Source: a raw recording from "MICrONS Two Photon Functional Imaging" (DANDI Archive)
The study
MICrONS imaged excitatory neurons in about a cubic millimetre of one male mouse's visual cortex (P75-P81), at the junction of primary visual cortex and three higher visual areas. The same tissue was later reconstructed by electron microscopy, to relate visual responses to synaptic wiring.

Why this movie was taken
It is one excerpt of many scans made to collect single-cell visual responses; it was not chosen for any event. The awake mouse is head-fixed on a treadmill, with the screen in its left visual field. Two-photon fluorescence (920 nm) shows GCaMP6 in excitatory neurons, brighter as calcium rises with firing. Single panel, one plane 380 µm deep (field 6 of 8), 1100 x 620 µm, 2.5 µm per pixel. 188 frames, about 0.32 s apart, 0-59.38 s; each averages two raw frames, with light smoothing and fixed contrast, so fast events are blurred. No motion or bleaching correction; orientation may be rotated or mirrored; area borders are unmarked. Screen: film excerpt to 3.8 s; sports videos from 3.9, 13.9 and 24.0 s; rendered first-person 3D scenes from 34.1, 44.1 and 54.2 s. The treadmill was essentially still; pupil radius varied between about 32 and 58 camera pixels (3 s means).

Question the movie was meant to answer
Which cells in this plane change brightness, when, and is there any relation to the screen clips or pupil size?

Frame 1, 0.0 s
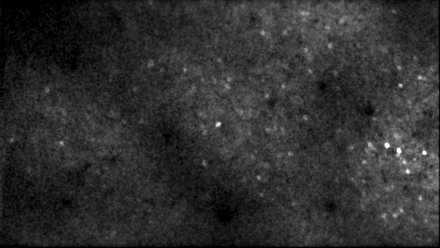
This plane cuts through excitatory neurons of mouse visual cortex about 380 µm down, probably near the layer 3/4 border. These cells receive thalamic and recurrent cortical input, and each spikes when the film matches its preferred location, orientation or motion, with gain also set by arousal, which pupil size partly tracks. Spikes open voltage-gated calcium channels; calcium binds GCaMP6 and raises its fluorescence within tens to hundreds of milliseconds, followed by a slower decay as calcium is cleared, so brightness is a smoothed record of recent firing. The diffuse glow between somata is neuropil, the pooled signal of dendrites and axons. The dark round gaps are probably vessels in cross-section, and the broader dim zones may be shadows of vessels above or weaker expression.

During the film excerpt, activity looks sparse: most somata barely exceed the neuropil, while one isolated cell mid-field and a loose cluster of four very bright somata, with dimmer neighbours, stand out. Those cells may be firing, but high resting calcium or strong indicator expression would look the same in one frame. Only their rise and fall across the coming sports and rendered clips can separate these, and with each clip seen once here, any link to content or pupil will be tentative.

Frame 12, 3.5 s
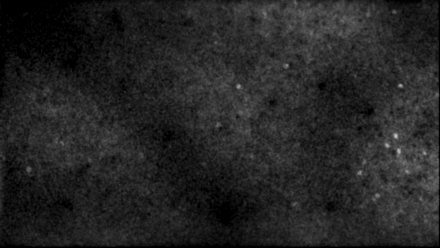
The bright cells of the first frame are mostly coming down from recent firing while a few other neurons take their turn, all within the film excerpt. The isolated mid-field soma loses nearly half its signal over neuropil by 1.3 s and three quarters by 3.5 s, and the four cluster cells fall by half to two thirds over the same 3.5 s, which favours calcium transients over fixed strong expression. The slower start to the cluster's fade may reflect some continued spiking, since silent cells would usually clear calcium faster.

Meanwhile, a neuron on the cluster's edge brightens from 1.3 s, peaks near 2 s and wanes. Another mid-field cell switches on between 1.3 and 1.6 s, and a cluster neuron beside the original bright pair peaks near 2.5 s. Such staggered turns would fit cells tuned to different features of a changing scene, though spontaneous firing could look the same.

Neuropil also dims by about a tenth to a sixth, suggesting less pooled activity. The sports clip, starting at 3.9 s, cannot explain any of this.

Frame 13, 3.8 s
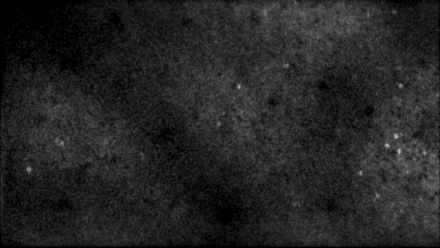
One neuron far from the bright cluster, on the opposite side of the plane, may be starting to fire as the film excerpt ends. This isolated soma had been faintly visible since about 2.2 s and is now clearly brighter than at 3.5 s, which would fit calcium entering with a few new spikes. A close pair of small spots nearby also gains a little, but this frame is grainier than its neighbours, so that rise is not secure. The mid-field cells that were fading change no more than the noise over this single step.

The cluster somata are still among the brightest cells, so their earlier fade was only partial: continued spiking or a high fluorescence baseline could be holding them up.

The sports clip starts only now. Retina-to-cortex delay plus GCaMP's rise time make it an unlikely cause, so this change more probably belongs to the film's last moments or to spontaneous activity.

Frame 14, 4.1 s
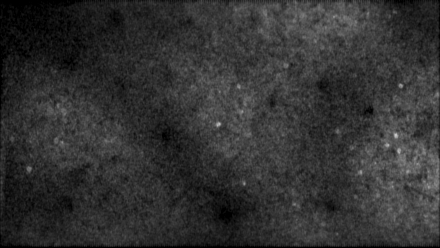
Neuropil brightens across the whole plane just as the sports clip begins. Its median rises by about a quarter between 3.8 and 4.1 s, every part of the plane gains, and brighter tissue gains most, as expected if many dendrites and axons take up calcium together. The scene changed about 0.2 s earlier, enough time for a first cortical response, so a volley of visually driven input is the likeliest cause, though one trial cannot exclude a chance surge. In mouse V1, neuropil responds to visual stimuli more reliably than neighbouring somata (PMC5519560).

The clearest single cell is the isolated mid-field neuron that faded during the film: it is again among the brightest, back to about two thirds of its first level. Three main cluster somata persist, and the far-side soma seen at 3.8 s dims but stays above its 3.5 s level.

A thin dark streak near the cluster, and the loss of a soma beyond it, could come from a slight movement or a capillary crossing the plane. Vessels elsewhere keep their contrast, so focus does not explain the plane-wide rise.

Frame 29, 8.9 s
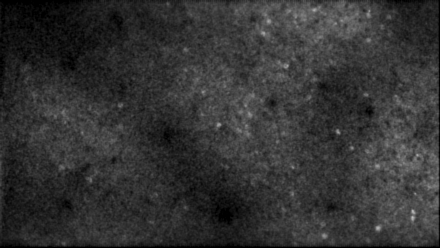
The response that followed the sports clip's start dies away, and then a different set of neurons begins to fire within the same clip. Neuropil peaks near 4.4 s, about a third above its 3.8 s level, and sinks over the next 2 s, a time course that fits pooled calcium from one brief volley being cleared. The main cluster somata stop dominating over the same period: only one still stands out at 5.1 s, and by 5.7 s they have nearly merged with the neuropil, which argues against the high fixed baseline I left open earlier. A neuron beside a round vessel and a close pair on the far side brighten from about 4.4 s and then fade, so they may belong to the same response.

A quiet stretch follows around 6.4-7.6 s, with almost no cell standing out. By 8.3 s an adjacent pair beyond the old cluster is bright and stays so at 8.9 s, an isolated soma nearby strengthens, and others light up in distant parts of the plane.

The main vessels keep their places and contrast, so new firing is likelier than drift. The clip began over 4 s earlier, so its onset cannot explain the later group; changing content, arousal or spontaneous activity could.

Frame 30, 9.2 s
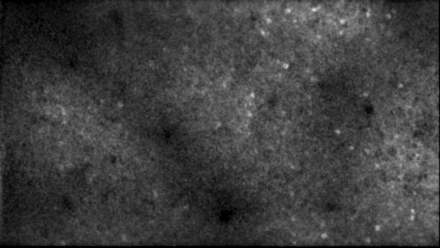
Pooled activity climbs across the whole plane. Neuropil rises by about a sixth in one step, in every region including the dim far side, so dendrites and axons over a millimetre of cortex share the increase. Vessels and other dark gaps keep their overall contrast; the round mid-field one looks paler, but by little more than its usual frame-to-frame variation, so a change of focus is an unlikely cause.

Somata join in. A mid-field neuron near that vessel now stands out sharply, and several cells in a dense group at the plane's edge brighten. The isolated mid-field soma dims by about a third, showing that single cells can fall while pooled activity rises. The adjacent pair and the isolated soma near it persist, slightly dimmer.

The same sports clip has been running for over 5 s, so its onset cannot explain this step. Changing content, a shift of internal state or spontaneous activity all remain possible; the pupil was still wide just before this (mean radius 52 over 6-9 s).

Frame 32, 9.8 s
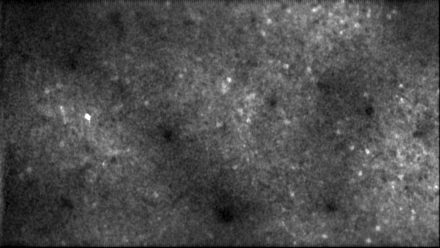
Firing spreads quickly through the plane. Neuropil gains roughly another fifth between 9.2 and 9.8 s, and somata switch on in the far side, mid-field, dense edge group and old cluster region, so shared input is recruiting many cells within about a second.

The strongest single event is a neuron on the previously dim far side. At 9.2 s it is indistinguishable from the neuropil, at 9.5 s it is a modest spot, and by 9.8 s it saturates the display, as expected if calcium builds up over several spikes. A neighbour that brightened with it looks like a short streak by 9.8 s; this could be brief motion smear, a dendrite or two close cells. A closely spaced mid-field pair also appears at 9.5 s and persists.

The neuron I favoured beside the mid-field vessel stands out less mainly because the neuropil around it has risen. Vessel contrast hardly changes over these steps, so a depth shift is not needed to explain the rise. The clip is unchanged, so its onset cannot be credited.

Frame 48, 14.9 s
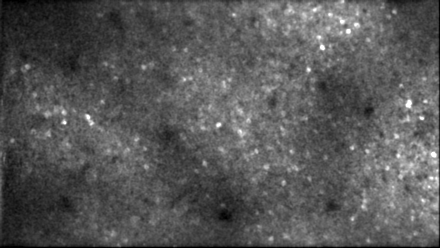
The plane settles into a sustained high-activity state. Neuropil holds at about one and a half times its 8 s level from 10.2 s onward, and the number of bright somata keeps climbing, nearly doubling between 10 and 15 s. The pupil narrows as this builds, from a mean radius of 54 over 9-12 s to 46 over 12-15 s, so the neural rise starts before the recorded constriction.

Within it, cells keep separate time courses. The far-side neuron that saturated at 9.8 s stays very bright through 14.3 s, so it probably kept spiking, though saturation hides any rise or fall. Its streaked neighbour is seen later as compact somata. The isolated mid-field soma peaks near 11.4 s, falls below half by 13.3 s and peaks again by 14.6 s; the close mid-field pair fades, recovers by 13.3 s and eases again.

A new sports clip starts at 13.9 s. A cell touching the saturated far-side neuron switches on from 14.3 s, and a soma near the dense edge group by 14.9 s, as a visual response would allow. Cells were already switching on at a similar pace before the clip, so these are weak evidence, and neuropil barely steps.

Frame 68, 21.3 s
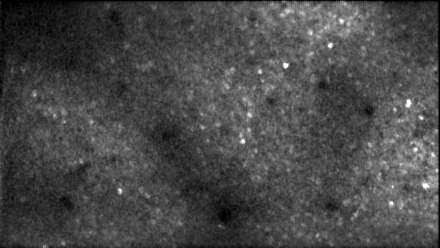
High activity continues while it passes between neurons, and then begins to fall. Bright somata stay as numerous, and neuropil as high, as at any time so far until about 19.7 s, while the pupil is small (mean radius 35 over 15-21 s). By 21.3 s neuropil has dropped by more than a tenth and bright cells are thinning out.

Each cell follows its own course. On the far side, two touching somata start out bright. The one that saturated at 9.8 s fades by about 18 s, while its partner peaks near 17.5 s, stays bright to 19.7 s and nears background by 21.3 s. A nearby soma rises and falls around 17-18 s. Next, two cells beside an oblique dark gap, probably a vessel, switch on by 18.1 s, peak near 19 s and wane while the gap stays visible, favouring calcium transients. A separate soma below brightens from 19.4 s and is still bright at 21.3 s.

In mid-field, one neuron stays bright from 19.1 s to 21.3 s, another switches on at 19.7 s and a third saturates in one step at 21.0 s, as neuropil falls. Such selective recruitment fits changing scene features or a change of state; clip onset cannot explain these late, staggered responses.

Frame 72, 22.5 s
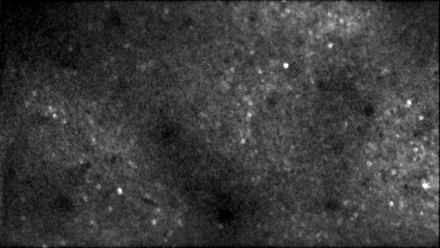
The high-activity state is ending. Neuropil falls by nearly a fifth across the plane in 1.2 s, and somata that were bright at 21.3 s typically lose about a quarter of their signal over neuropil, as expected if spiking slows in many cells together and calcium is cleared. The pupil is widening again (mean radius 35 over 18-21 s, 42 over 21-24 s), so a change of internal state could be shared by the whole population.

The fall is not uniform. The mid-field neuron active since 19.1 s loses over a third, whereas the one that appeared at 21.0 s stays saturated, so it probably keeps spiking. The far-side soma that had been climbing also stays bright, and a nearby far-side pair strengthens to about 22.2 s before easing. A touching pair opposite the far side begins to fade.

Ring-shaped somata, probably with GCaMP-poor nuclei, become easier to see near the bright tissue as neuropil falls. The vessels keep their overall contrast, so focus does not explain the dimming. The sports clip has run for over 7 s, so its onset explains none of this.

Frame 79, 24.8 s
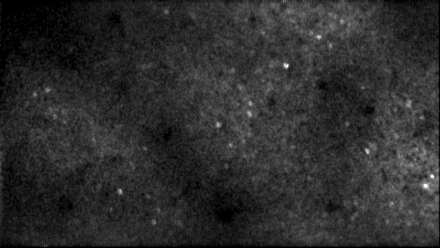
Population activity keeps falling through the switch to a new sports clip at 24.0 s, while a few cells take a turn. Neuropil recovers slightly to 23.8 s, then drops by about a fifth by 24.8 s, so there is no broad onset response; the pupil is widening over this period (mean radius 42 over 21-24 s, 48 over 24-27 s).

Most of the turnover in single cells begins before the switch. Two mid-field somata strengthen together around 23.5 s, and one of them is the isolated neuron that was bright at the start. The larger one stays visible through 24.8 s, which fits firing. A soma beside the dense edge group also appears at 23.5 s, and another across the vessel-rich dim zone is bright by 23.8-24.1 s, too early for a cortical response to the clip.

The best candidate for a clip response is a soma beside a persistently bright neuron on the side opposite the far side: it emerges at 24.5 s and is brighter by 24.8 s. One cell at one onset remains weak evidence.

The far-side pair and the sustained far-side soma weaken, while the mid-field neuron active since 21.0 s stays bright. Vessel contrast across the plane is steady, so firing and calcium clearance explain these changes better than a depth shift.

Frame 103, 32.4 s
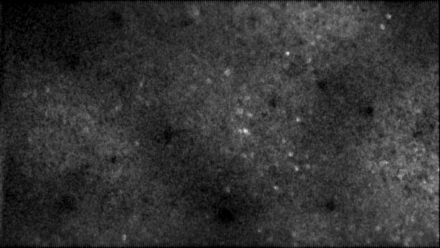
The population passes through its quietest spell yet and then recruits a small new set of neurons, all within one sports clip. By 26-29 s neuropil is at about half its 17-19 s level and only a handful of somata stand out. The bright somata of 24.8 s lose over half of their signal by 27.3 s, including the far-side soma and a strongly bright mid-field cell, as expected if spiking stops and calcium is cleared. My clip-response candidate flickers but is faint by 28.6 s, alongside its already bright neighbour. The pupil is wide during this lull (mean radius 48, then 54), the reverse of the busy period, when it was near 35.

During the lull, one mid-field neuron switches on by 28.6 s and fades slowly. Between 29.8 and 31.1 s several others join, including a soma next to the faded mid-field cell, which remains faintly visible and is therefore a separate neuron. Most of these are waning but still visible at 32.4 s, while a close mid-field pair and dimmer neighbours have been building since about 31.8 s.

Changing scene content could drive this modest wave, since the pupil stays wide; clip onset, over 4 s earlier, does not explain it.

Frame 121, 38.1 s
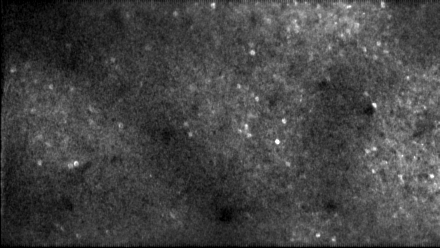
The switch to the first rendered 3D scene at 34.1 s is followed by a quick, scattered recruitment, the clearest somatic onset response so far, although fewer cells are bright than during the busy period at 15-20 s. The mid-field pair and its neighbours fade beforehand, and at 34.3 s most somata are still near neuropil level. By 34.6 s neurons are rising on the far side, in the dense edge group, mid-field and near the opposite edges, and by 35.2 s bright cells have about tripled in number and neuropil is up by about a fifth. This timing fits a visual response to a large change in scene. The pupil is at its widest (mean radius 58 over 33-36 s), so this rise does not accompany a constriction, but it is one trial.

Activity then diverges. A far-side soma saturates by 35.2 s, holds to about 36.5 s and has lost a third by 38.1 s, while a touching partner emerges from 36.5 s. Two neighbours wane. Other mid-field cells switch on one after another, and a soma beside a vessel lights up at 37.8 s, perhaps following later scene content. The oblique slit beside the saturated soma is visible before that cell brightens, so firing explains it better than a depth change.

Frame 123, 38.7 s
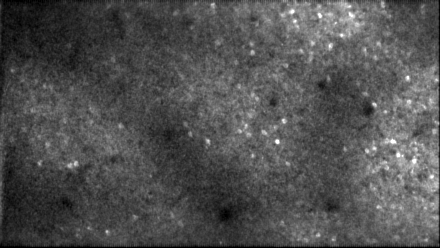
A new wave of firing builds within the continuing rendered scene. Neuropil rises again across most of the plane, and cells opposite the far side and in the dense edge group switch on nearly together. An adjacent pair and a separate soma opposite the far side jump from near neuropil level to bright in the single step to 38.4 s and hold to 38.7 s, when another soma lights up near them. Several dense-group cells also rise, as do two mid-field somata, one of them toward the far side, that had been near neuropil level. Near-coincident rises in separate groups could reflect shared visual drive, as when a moving feature enters neighbouring receptive fields, or a shift in the state of the whole population. At over 4 s after the clip began, its onset is an unlikely cause.

The saturated far-side soma continues a smooth decline that began near 36.5 s, and the vessel-side soma dims at 38.7 s, as calcium clearance would allow. The mid-field vessel looks sharper and the far-side slit fainter at 38.7 s, but vessel contrast over the plane as a whole is steady. One mid-field soma stays very bright throughout, probably still spiking.

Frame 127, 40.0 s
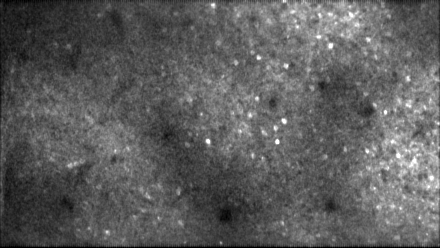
Pooled activity keeps climbing and firing spreads into mid-field, while part of the wave opposite the far side subsides. Neuropil grows by roughly a tenth over this second or so, and the pupil is narrowing (mean radius 55 over 36-39 s, 41 over 39-42 s), as it did during the earlier rise near 10-15 s.

One mid-field soma rises from near neuropil level at 38.7 s, shows a GCaMP-poor nucleus at 39.1 s, peaks at 39.4 s and eases slightly by 40.0 s. A neuron bordering the dense edge group climbs to near saturation by 39.1-39.4 s and holds. By 39.7 s a cell toward the far side strengthens and another emerges beside the persistently bright mid-field soma. These staggered, multi-frame rises favour spiking, perhaps as scene content changes. The adjacent pair opposite the far side fades gradually after 39.4 s, as calcium clearance would allow.

Several more mid-field somata stand out at 40.0 s as neuropil brightens. Vessel contrast is steady over these frames, so recruitment by shared input is a better explanation than a depth change, though each of these cells rests on one frame so far.

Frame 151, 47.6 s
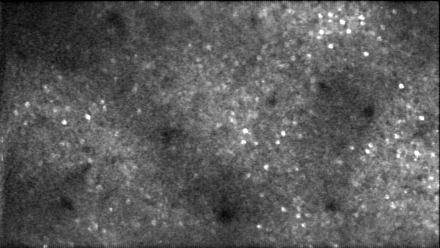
Activity reaches its highest level of the movie so far, and it does so late in the first rendered scene. From 40.0 to 43 s bright somata roughly double in number in all parts of the plane, exceeding the busy period at 15-20 s by about half, and neuropil peaks near 41.6 s at about twice its level in the 27-29 s lull. The pupil is small throughout (mean radius 41 falling to 34-35). The clip began 6 s before this rise, so a state change or later scene content fits better than onset.

Opposite the far side, one soma bright since 40.0 s is joined by close neighbours by 42.6 s; this small cluster stays brightest until about 45 s and is still visible at 47.6 s, while the vessel above it keeps its place. The dense edge group is strongly active by 43.8 s and remains so.

The switch to the second rendered scene at 44.1 s brings no comparable step: neuropil dips by a few percent, recovers within a second and holds near its peak to 46.4 s. Some cells fade as others rise. A mid-field pair strengthens around 46.4 s, and the far-side neuron that saturated at 9.8 s fires strongly again from 46.4 s, joined by neighbours at 47.6 s.

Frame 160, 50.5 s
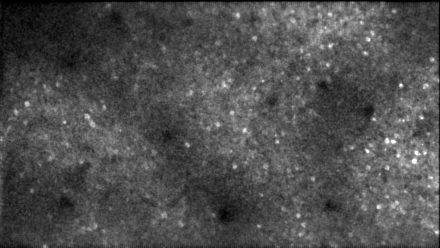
Firing ebbs across much of the plane during the second rendered scene, while a few mid-field neurons take staggered turns. The dense edge group loses its strong signal gradually, and most of the far-side neighbours that lit up by 47.6 s fade, as expected if spiking slows and calcium is cleared. Another mid-field soma emerges at 48.3 s, peaks around 48.6-48.9 s and wanes by 50.5 s. One below it appears by 48.6 s and weakens, while a third nearby remains visible throughout. The nearby round vessel keeps its place, favouring brief firing.

Neuropil falls by more than a tenth over these 3 s, suggesting less pooled input. A thin curved dark line, probably a vessel, is faintly visible from 47.9 s and clearest near 49.5 s, but vessel contrast as a whole is steady, so depth drift is not needed to explain the ebb. The pupil is at its smallest (mean radius 32 over 48-51 s), so the decline starts before any recorded widening.

Opposite the far side, an adjacent pair and a soma below it switch on by 50.5 s, probably new firing. Clip onset, over 4 s earlier, is an unlikely cause; later scene content or internal state could shape the turnover.

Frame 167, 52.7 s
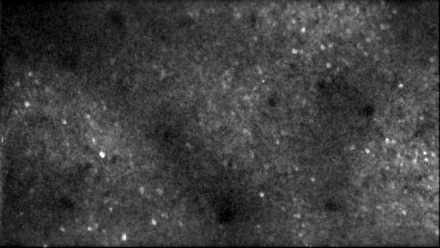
Population activity continues to fall while firing moves away from the cells opposite the far side and toward a few far-side neurons, still within the second rendered scene. The adjacent pair and the soma below it stay bright to about 51 s, then weaken over two seconds while the nearby dark vessel keeps its place and an isolated soma close to it stays visible, so calcium clearing as spiking declines explains the fade better than focus does. This also firms up my reading of these cells as active.

Bordering the dense edge group, a few somata switch on by 50.8-51.4 s and slowly weaken, a short staggered turn. On the far side, an adjacent pair peaks near 50.8 s and wanes. Another soma there rises over successive frames from 52.1 s and is very bright by 52.7 s, as does one near the plane's lower edge. Such stepwise growth fits calcium building up over repeated spikes. The far-side slit looks less defined, but vessels elsewhere do not change, so a depth shift is an unlikely cause.

Neuropil dims by roughly a sixth, suggesting less pooled input, as the pupil widens (mean radius 32 over 48-51 s, 42 over 51-54 s). The next scene has not begun, so it drives none of this.

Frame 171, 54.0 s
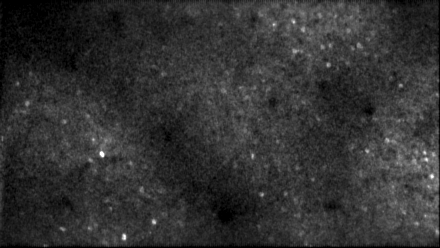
Pooled activity keeps easing as the second rendered scene ends, while a few neurons hold or start their firing. Neuropil dims further across the plane, and several far-side somata fade with it, as do the isolated cell and two somata opposite the far side that were bright at 52.7 s. Lower spiking with calcium clearance would do this. The pupil is widening as activity falls (mean radius 42 over 51-54 s, up from 32), so by that measure arousal is rising, not falling. Vessels keep their overall contrast, which argues against a focus change as the cause of so broad a dimming.

The very bright far-side soma keeps climbing and is saturated at 53.7 s, with the slit beside it distinct again, which favours repeated spiking. The lower-edge soma also stays bright.

A mid-field soma emerges by 53.3 s and strengthens to 54.0 s, and two dense-group cells rise from 53.7 s, consistent with new firing. A bright soma opposite the far side jumps up only at 54.0 s, so it is provisional. The third rendered scene starts at 54.2 s, too late to drive any of these.

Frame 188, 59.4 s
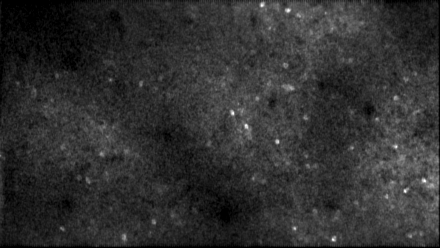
Activity is already low when the third rendered scene starts at 54.2 s, and it recovers only modestly, in a different set of neurons, about 3 s later. The dense edge group is fading at 54.9 s, and neuropil shows just a brief bump near 55.3 s, so this switch, like the second, brings no broad recruitment like that after 34.1 s. The provisional soma opposite the far side stays bright to 54.9 s before fading, which supports firing.

The best onset candidate is a soma near a vessel there: it emerges at 54.9 s, saturates by 55.3 s and slowly wanes while the vessel stays put. A few far-side cells brighten faintly at 55.3 s too. The saturated far-side soma fades over several seconds, consistent with spiking slowing and calcium clearing.

From about 57.2 s a mid-field soma and cells opposite the far side light up; more join by 58.4 s, and two further mid-field somata by 59.4 s. Later scene content could drive this. The pupil stays fairly wide (mean radius 45, then 48) while neuropil stays near the level of the earlier lull. Across the movie, activity rises and falls plane-wide in two long waves, high when the pupil is small and low when it is wide, with turnover among cells on top.

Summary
Excitatory neurons in this plane of visual cortex fire in two long plane-wide waves, with individual cells taking turns inside them. Spikes admit calcium, GCaMP6 brightens and then fades as calcium is cleared, while neuropil pools signal from dendrites and axons. The cluster bright during the film excerpt declines by 5.7 s, and neuropil jumps by about a third just after the first sports clip starts at 3.9 s. From about 8.5 s neuropil climbs everywhere, reaches roughly 1.8 times its quiet level by 17-19 s with about ten times as many bright somata, and falls back by 26 s. After a lull near 26-29 s, the first rendered scene (34.1 s) is followed within 0.5-1 s by scattered recruitment. A second, larger wave then builds from 37.5 s, peaks at 41-47 s at about twice the quiet level, and fades by 54 s; a small new set lights up from 57 s. Vessels keep their overall contrast through these changes, so firing explains them better than depth shifts.

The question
Partly. Many cells change, and when they do can be read directly: the early cluster (0-5.7 s), a far-side soma (9.8-14.9 s, and again from 46.4 s), its touching partner (14.3-20.6 s), and large populations at 10-21 s and 38-51 s. The link to clips is limited. The 3.9 s switch is followed by a neuropil response and the 34.1 s switch by a response in neuropil and cells; the 13.9, 24.0, 44.1 and 54.2 s switches bring no comparable step, though single cells emerge at 14.3, 24.5 and 54.9 s. Both long waves start and end within clips. The relation to pupil is strong in this excerpt and inverse: neuropil and pupil radius, in 3 s means, correlate at r = -0.73, and at -0.91 when the pupil is read one window (3 s) later. Both waves coincide with a small pupil (about 32-41) and the lull with a wide one (48-54). This rests on only two slow cycles. Three other excerpts from the same mouse show no such coupling (same-window r from -0.13 to 0.26), and in one of them brightness nearly doubles while the pupil barely changes. Internal state, screen brightness acting on both, or coincidence could each explain it.

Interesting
1. Population activity rises before the pupil narrows. Arousal can lower baseline activity in visual cortex: in voltage imaging it depolarised V1 and then hyperpolarised it, and only hyperpolarised a secondary visual area (PMC5883328). A quieter, lower-arousal state could therefore favour these waves. Sure of the waves, unsure of the cause. Test: use the full-length pupil trace and screen luminance over the whole scan, and repeat clips at matched pupil size.

2. Some neurons are active under unlike clips. A mid-field soma at one position stands out at 9.2, 21-25 and 39-40 s and is faintly visible at 59.4 s; another is bright at 40.0 and 59.4 s; a far-side cell saturates in both waves. They could be broadly tuned, excitable or coupled to state. Moderately sure of recurrence, unsure of cause. Test: repeat the clips, match cells across scans and compare response reliability.

3. Touching neurons diverge: one far-side cell fades by about 18 s, while its partner, silent until 14.3 s, lasts to about 20 s. Adjacent cells may receive different inputs. Fairly sure of the divergence. Test: demix their signals, measure their tuning and compare their synaptic inputs in the electron microscopy reconstruction.

